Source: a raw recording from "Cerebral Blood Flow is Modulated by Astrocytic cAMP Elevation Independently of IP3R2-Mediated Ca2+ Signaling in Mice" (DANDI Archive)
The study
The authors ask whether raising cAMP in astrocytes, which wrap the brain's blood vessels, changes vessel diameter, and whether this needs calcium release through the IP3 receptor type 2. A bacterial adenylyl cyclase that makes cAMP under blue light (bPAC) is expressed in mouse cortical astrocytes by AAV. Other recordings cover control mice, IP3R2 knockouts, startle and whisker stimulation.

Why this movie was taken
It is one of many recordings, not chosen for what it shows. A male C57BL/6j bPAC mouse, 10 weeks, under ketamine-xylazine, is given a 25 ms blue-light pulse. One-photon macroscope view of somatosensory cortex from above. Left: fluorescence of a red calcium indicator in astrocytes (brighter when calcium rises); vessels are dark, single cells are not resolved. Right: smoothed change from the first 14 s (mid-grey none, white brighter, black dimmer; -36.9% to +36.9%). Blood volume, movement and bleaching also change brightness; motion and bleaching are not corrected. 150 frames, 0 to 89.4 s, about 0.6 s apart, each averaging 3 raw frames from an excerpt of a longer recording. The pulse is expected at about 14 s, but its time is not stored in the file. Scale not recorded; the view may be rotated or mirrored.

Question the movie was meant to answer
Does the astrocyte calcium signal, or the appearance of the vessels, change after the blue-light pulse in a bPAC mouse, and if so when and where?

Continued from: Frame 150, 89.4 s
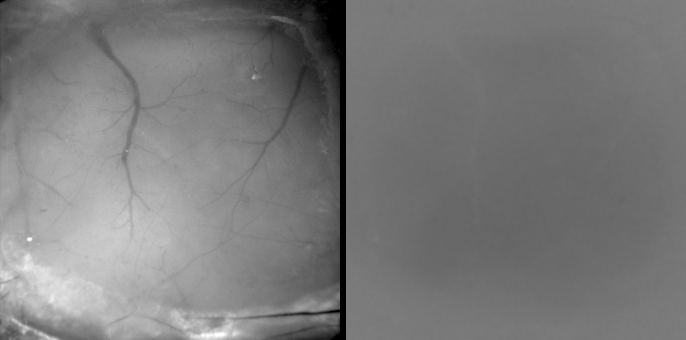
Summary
Astrocytes tile this cortex and wrap its vessels. They store calcium in the endoplasmic reticulum, and bPAC lets blue light raise their cAMP. They stayed near baseline until about 16 s, then raised calcium together in the lower-central cortex. By 19.8 s the indicator was roughly 30% above baseline at the centre, with weaker responses between the vessels and near the top of the window. The rise strengthened in place without a travelling front, suggesting a shared drive. It peaked near 23 s, when the centre exceeded the map's range. The signal then fell almost steadily, at about half the speed of the steepest rise. The centre faded fastest, so the last excess lay toward the window's lower margin. The signal neared baseline at 32.4 s and was below it by 34.2 s. The undershoot reached about 8% near 50 s and eased to about 7%; allowing for the slow dimming seen in control mice, partial recovery is probable. Lasting low calcium, extra capillary blood and bleaching could each contribute. The large vessels' trunks kept their width within about 1%, and cAMP itself was not measured.

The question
Largely answered for calcium, not for vessels. The astrocyte signal clearly changes after the expected pulse: it starts at 16-17 s in the lower-central cortex (17.4 s), climbs steeply (18.6 to 21.6 s), peaks near 23 s, and ends by about 33 s. Three other bPAC recordings, one from the same animal, surge at the same time, and two control mice given the pulse do not, so bPAC is the likely cause although the pulse time is not stored. The later dimming (34.2 to 89.4 s) is real as a signal change, but may not all be calcium: controls without a surge lose 3-4% by the end. The large vessels show no measurable dilation or constriction; faint lines along them in the map also occur in controls, and changes too small to resolve are not excluded. Dependence on IP3R2 was not tested here.

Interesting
1. The undershoot overlaps the activated cortex and outlasts the surge (39.6 to 89.4 s). Its presence is fairly certain, since at about 7-8% it exceeds the slow dimming of controls, but its cause is not. It could mean unfilled stores, cAMP signalling holding calcium low, or more capillary blood. Imaging a calcium-insensitive red protein, or blood volume by reflectance, would separate these.

2. The response rises in place after a lag of 2-3 s if the pulse came at 14 s, and its centre fades fastest at first. I am fairly confident of the pattern. bPAC stays active for about 10 s after a flash in oocytes (PMC8522238), so cAMP may build to a threshold for calcium release, with depletion or inactivation where release is strongest. Varying pulse dose and mapping bPAC expression, with a recorded pulse time, would test this.

3. A thin brighter line follows both large vessels late on (47.4 to 89.4 s), with small fluctuations shared between them. Control mice show similar lines, so tissue dimming more than blood is the likelier cause; confidence that the vessels constrict is low. The fluctuations could be slow changes in blood content, calibre or focus. Two-photon diameter measurements with labelled plasma would decide.

